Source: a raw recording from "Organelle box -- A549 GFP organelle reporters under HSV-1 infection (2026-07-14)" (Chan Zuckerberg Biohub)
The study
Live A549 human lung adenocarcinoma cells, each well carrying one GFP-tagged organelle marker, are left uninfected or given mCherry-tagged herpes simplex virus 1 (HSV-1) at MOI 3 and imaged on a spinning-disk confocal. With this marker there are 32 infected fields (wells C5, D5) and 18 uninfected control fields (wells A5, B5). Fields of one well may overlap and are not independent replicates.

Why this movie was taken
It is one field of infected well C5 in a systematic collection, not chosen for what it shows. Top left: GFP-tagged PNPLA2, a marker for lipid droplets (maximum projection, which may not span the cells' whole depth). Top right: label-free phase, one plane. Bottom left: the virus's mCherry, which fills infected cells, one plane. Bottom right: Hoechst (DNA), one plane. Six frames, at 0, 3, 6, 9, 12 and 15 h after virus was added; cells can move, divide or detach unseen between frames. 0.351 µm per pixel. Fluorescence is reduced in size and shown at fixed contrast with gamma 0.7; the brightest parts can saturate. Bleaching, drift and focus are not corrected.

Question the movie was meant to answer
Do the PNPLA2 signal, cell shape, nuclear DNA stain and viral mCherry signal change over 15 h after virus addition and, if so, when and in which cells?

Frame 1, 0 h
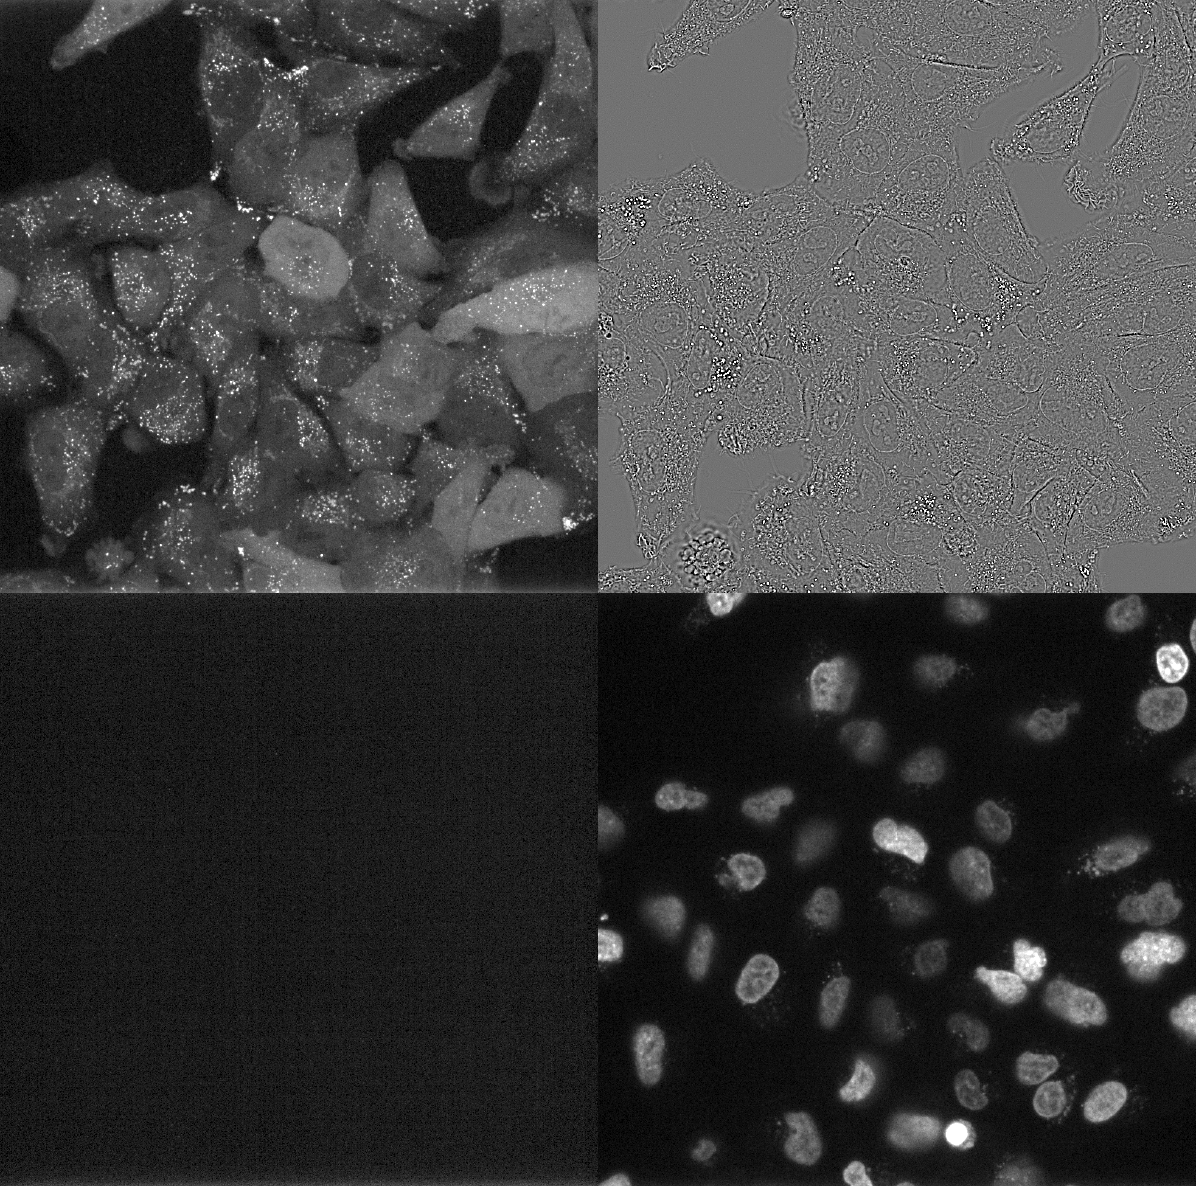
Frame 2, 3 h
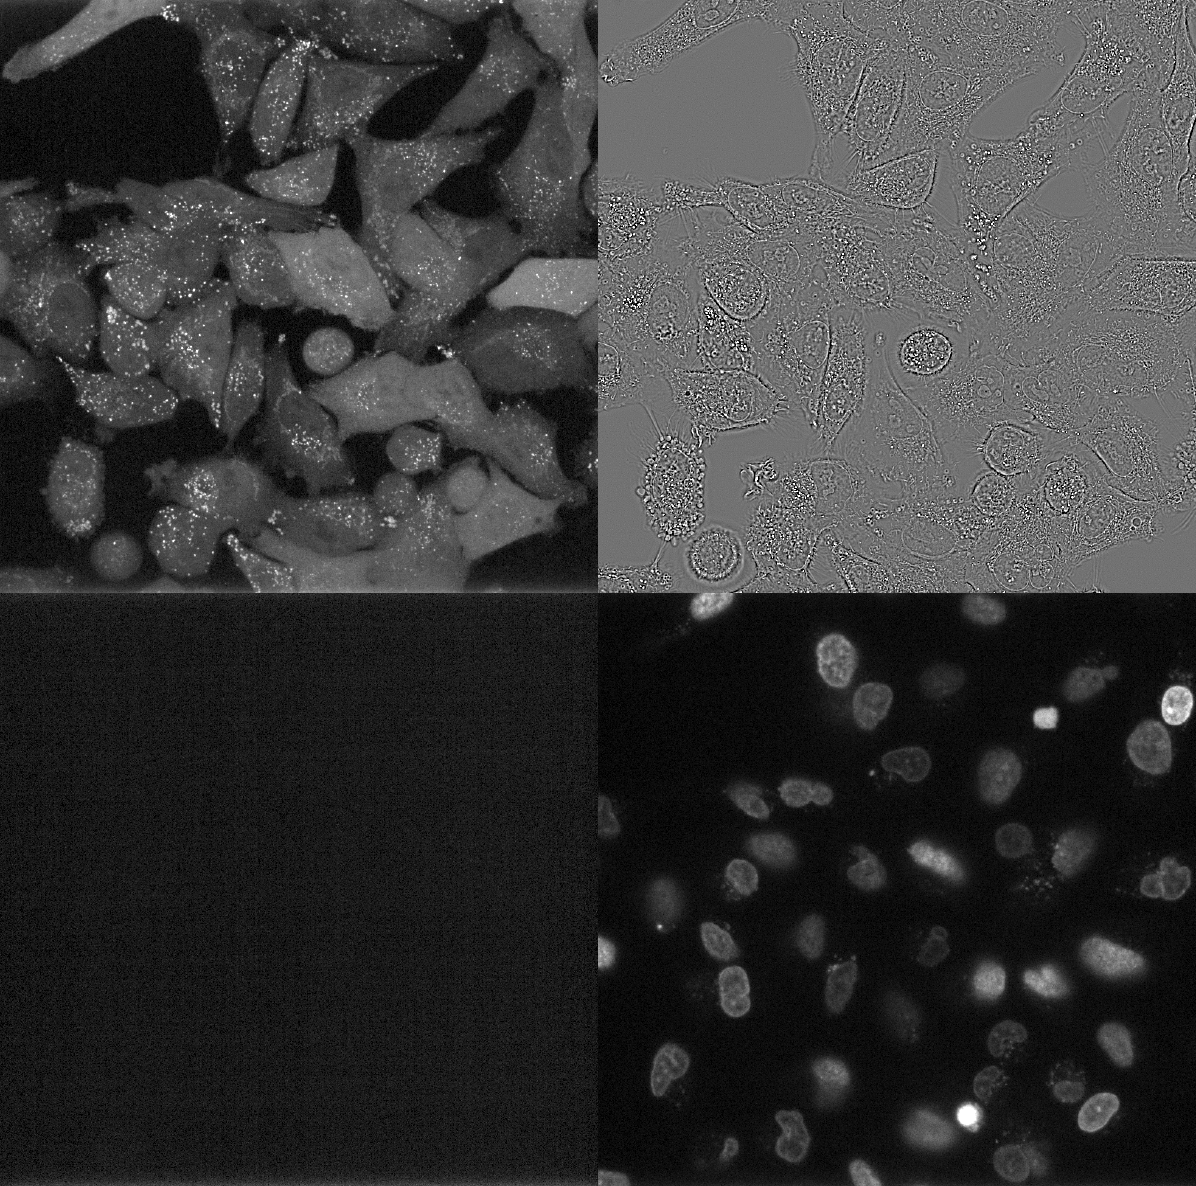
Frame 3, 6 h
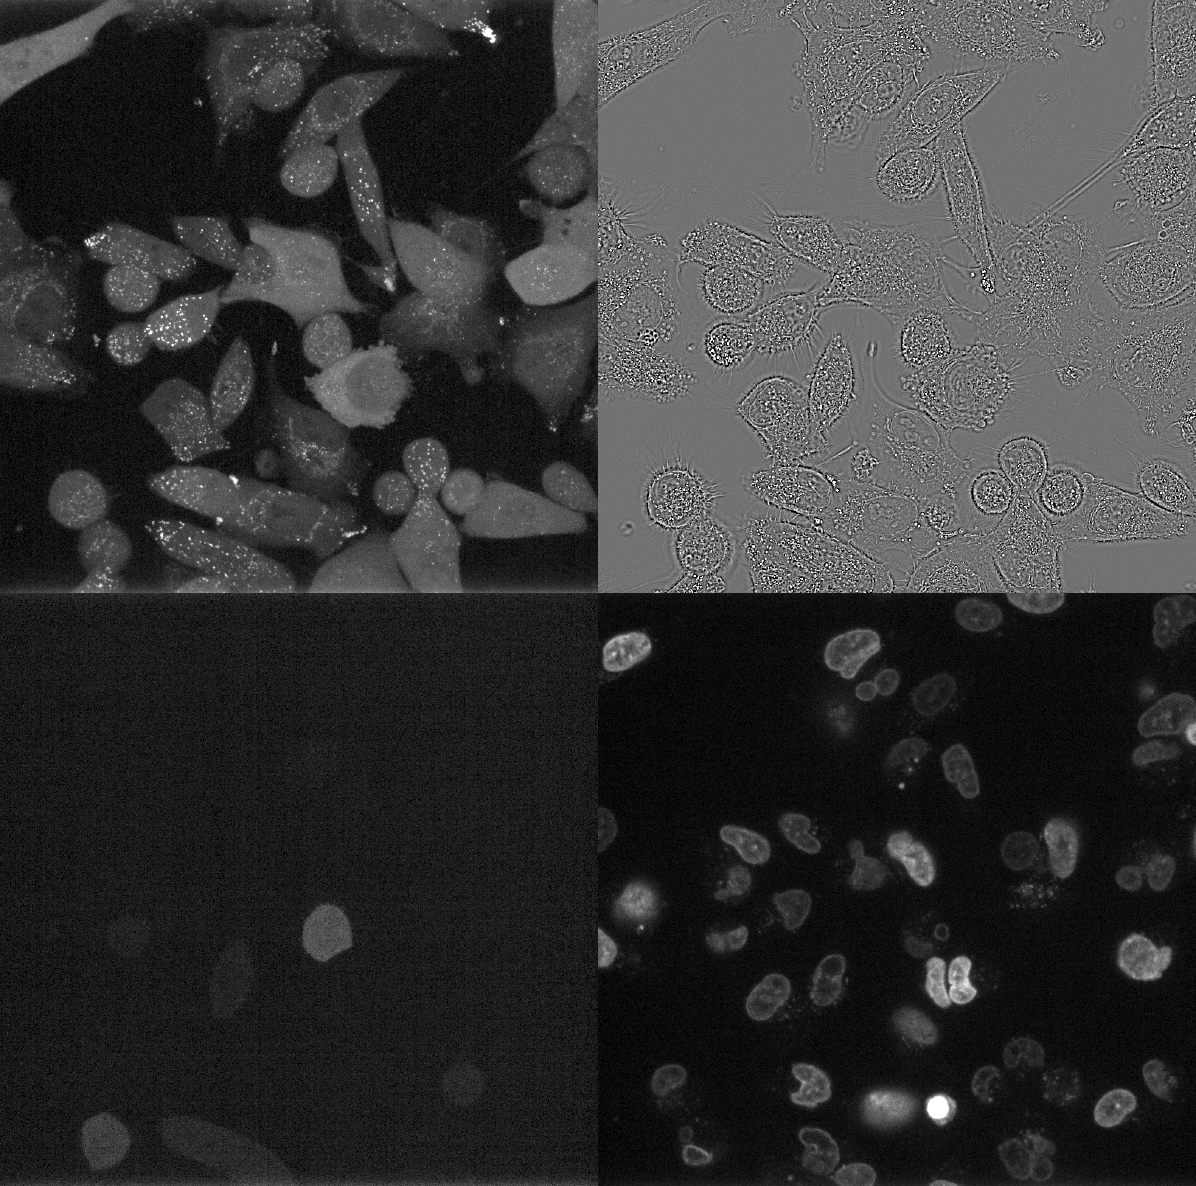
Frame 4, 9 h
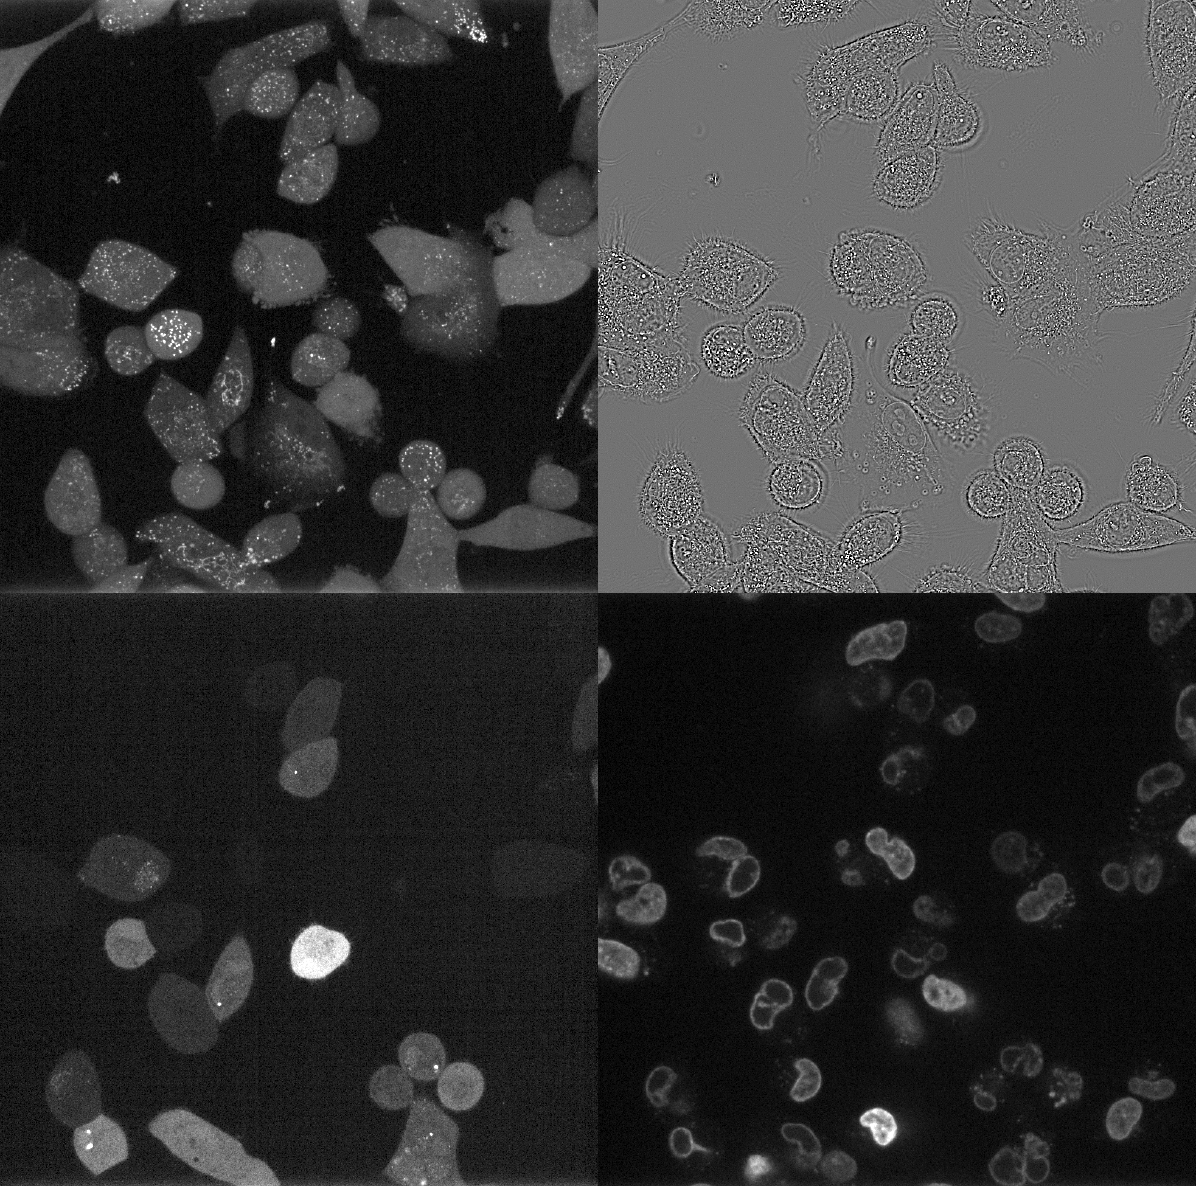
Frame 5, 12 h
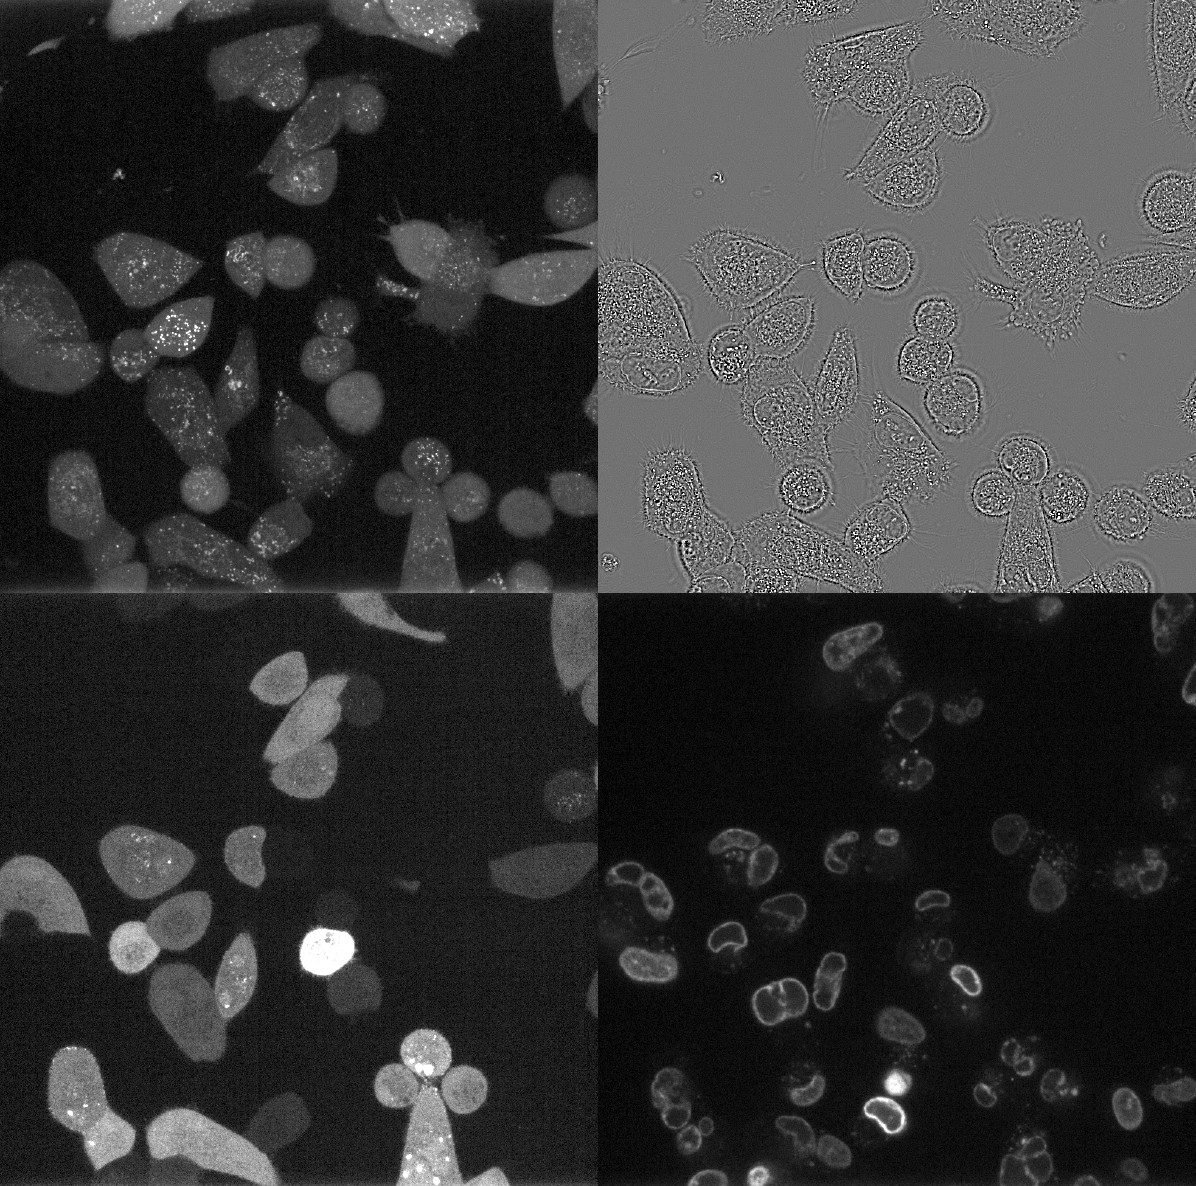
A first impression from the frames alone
Cells contract hours before detectable viral reporter, and in more cells than express it. Seen: cells draw in and round from 3 h and the sheet is widely open at 6 h, when only about seven cells show mCherry. The bottom cluster is round and mostly mCherry-negative at 6 h, then positive throughout at 9 h. The notes report that compared uninfected fields stay spread. Known: if MOI 3 holds for these cells and infectious doses are Poisson-distributed, about 95% of cells should receive virus. Inference: early contraction may be a better sign of infection than mCherry, driven by entry, tegument or immediate-early proteins. A soluble factor in the inoculum, or signals from infected neighbours, could instead contract uninfected cells. The reversibility in some cells argues against simple death.

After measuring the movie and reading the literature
Many infected cells shrink before their viral marker shows
After herpes simplex virus is added, many lung cancer cells pull in before the red viral marker can be seen in them (in the main field, all 10 followed cells that turned red at 9 hours were already small at 6 hours), while cells in two uninfected fields kept spreading.

The causal tests this claim needs (virion-free or inactivated inoculum, entry block, an immediate-early stain) cannot be run on these movies, and the per-cell timing test is not significant alone in two of the three fields where it was run singly. With that said, the visible event is real.

In the main field the cell-covered area falls from 0.77 at 0 h to 0.51 at 6 h and 0.40 at 9 h while nuclei counts hardly change, so cells shrink rather than leave. At 6 h, 20 of 30 measurable cells are contracted and 16 of those 20 lack mCherry. The cluster near the bottom edge is rounded and nearly dark at 6 h, then bright at 9 h. Cover falls in all four infected fields opened and rises over the movie in both uninfected fields. Maximum projection cannot shrink cells, and single-plane phase shows the same fall.

Does this mark each cell's own infection or a response of the whole well? In the main field all 10 followed cells that turned red at 9 h were contracted at 6 h, against none of 4 that turned red at 12 h. Pooling four fields, cells dark at 6 h measured 347, 559 and 647 µm² for onset at 9, 12 and 15 h (34, 8 and 12 cells; rho 0.67). Late-onset cells kept 0.88 to 1.35 of their starting area at 6 h and were small by 15 h; starting size did not predict onset. A factor acting equally on every cell does not predict that order, so I favour a largely cell-autonomous early cytopathic effect, about 0.7.

Several results go the other way. D5_5 shows no ordering (p 0.53), has small late-onset and never-positive cells at 6 h, and had 10 of 22 cells contracted already at 0 h. C5_7 alone gives p 0.30. Ten never-positive cells also shrank, and including such cells weakens the trend to p 0.12 in cells tracked from 0 h. At 3 h only the earliest group had clearly contracted. One control had 6 of 18 small cells at 3 h. The single mCherry plane may detect flat cells late. The one-frame lead is measured for early-onset cells only. 'More cells than express it' largely resolves by 15 h in the main field.

No paper accompanies the record. The nearest opened result is a live study of HSV-1 in HeLa with cytopathic effect from 8-10 h; rounding linked to focal adhesions and asynchronous onset are also published. What I did not find in ten searches is shape ordered by each cell's own reporter onset. That is a useful measurement of a familiar effect, not a new phenomenon.

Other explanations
1. Soluble inoculum factor, medium change or paracrine signal acting on all cells: shared exposure predicts similar shrinkage whatever the onset. Against: the pooled ordering and late-onset cells with 6 h/0 h ratio 0.88-1.35 (n=12). For: D5_5, where late and never-positive cells were small at 6 h, and 10 never-positive cells that shrank. Not testable without virion-free inoculum. About 0.15 as the main cause; a mixed cause is open.
2. Detection artefact: flat cells put less mCherry in the single slice and so seem later. Measuring over the nucleus reduces but does not remove this; area at 0 h does not predict onset (rho -0.22, p 0.24, n=30). Late-onset cells had lower rim ratios at 6 h (0.82 against 0.98), but that ratio has the same confound. About 0.1 as the main cause; it probably stretches the lag.
3. Small cells infected or expressing faster: not supported by 0 h area, though n is small.
4. Cell loss, imaging stress, drift or splicing: nuclei counts are steady in the main field and controls imaged alike spread. Unlikely.
5. Simple death: many contracted cells turn mCherry-positive later, and one partly respreads from 9 to 15 h. Unlikely for those cells; no viability stain.
6. Mitotic rounding: contraction lasts many hours in most cells. Unlikely as the main cause.

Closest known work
Nearest: PMC6249643 (opened, passages): live HSV-1-GFP HeLa at MOI 10, cytopathic effect from 8-10 h; its introduction says virus-induced CPE apparently proceeds cell-autonomously. Same: live HSV-1 shape change with a fluorescent reporter. Differs: at least 10 cells per time point, CMV-driven reporter, no test of shape against each cell's reporter onset in the passages read. Left as new: only that ordering, in A549, mainly from one field and the pool.
PMC5215335 (opened, passages): HSV-1 infected cells round; loss of pUL7-pUL51 makes them smaller and rounder sooner, tied to focal adhesions. Differs: fixed cells and mutants, no per-cell timing.
PMC5671993 (opened, passages): mCherry HSV-1 in Vero cells at MOI 5, onset differs by more than 3 h between cells, mostly 100-300 min. Same: asynchronous onset. Differs: no shape measurement in passages read.
PMC6570482 (opened, passages): most exposed cells carry some viral transcripts and a low-expressing group is abortive; relevant to never-positive cells. No shape measure in passages read.
PMC2882321 (opened, passages): ICP0 dismantles microtubules, a candidate cause; no shape data found by the text search.
PMC6832731 and PMC5378911 (not opened, abstracts): chromatin marginalization in HSV-1.

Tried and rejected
Initial size as the cause of onset order: not supported (rho -0.22, p 0.24, n=30). 3 h area as predictor: positive in the pool (rho 0.43, p 0.001, n=55, middle threshold, includes 6 h onset) but not for onset 9-15 h (rho 0.24, p 0.20; 3 h/0 h ratio rho 0.33, p 0.07, n=30), so contraction at 3 h is claimed only for the 6 h-onset group (ratio 0.71, n=12). Including never-positive cells weakens the 6 h trend (rho 0.44 at the middle and 0.35 at the low threshold; 0.24, p 0.12, n=40 in cells tracked from 0 h). Single fields: C5_7 p 0.30, D5_5 p 0.53. 'More cells than express it' holds at 6 h but mostly vanishes by 15 h in the main field; in D5_5 8 of 21 and in C5_7 4 of 24 contracted cells were still negative at 15 h.
Could processing create it? GFP is a maximum projection, which would not make cells shrink, but thin dim edges can fall below threshold; cover falls at three thresholds and in single-plane phase, and in-cell GFP in the main field is steady to 9 h (74 to 75). It dims in C5_7 (78 to 54 by 15 h), so late cover there is partly affected; controls dim as well yet gain cover. Gamma and fixed contrast raise the mCherry detection limit and may lengthen the lag. The mCherry threshold gave 0-2 false positives per control frame when edge cells were included.
Poisson 95% figure not used: MOI on these cells is unverified. Reversibility: one partial respread, by eye.

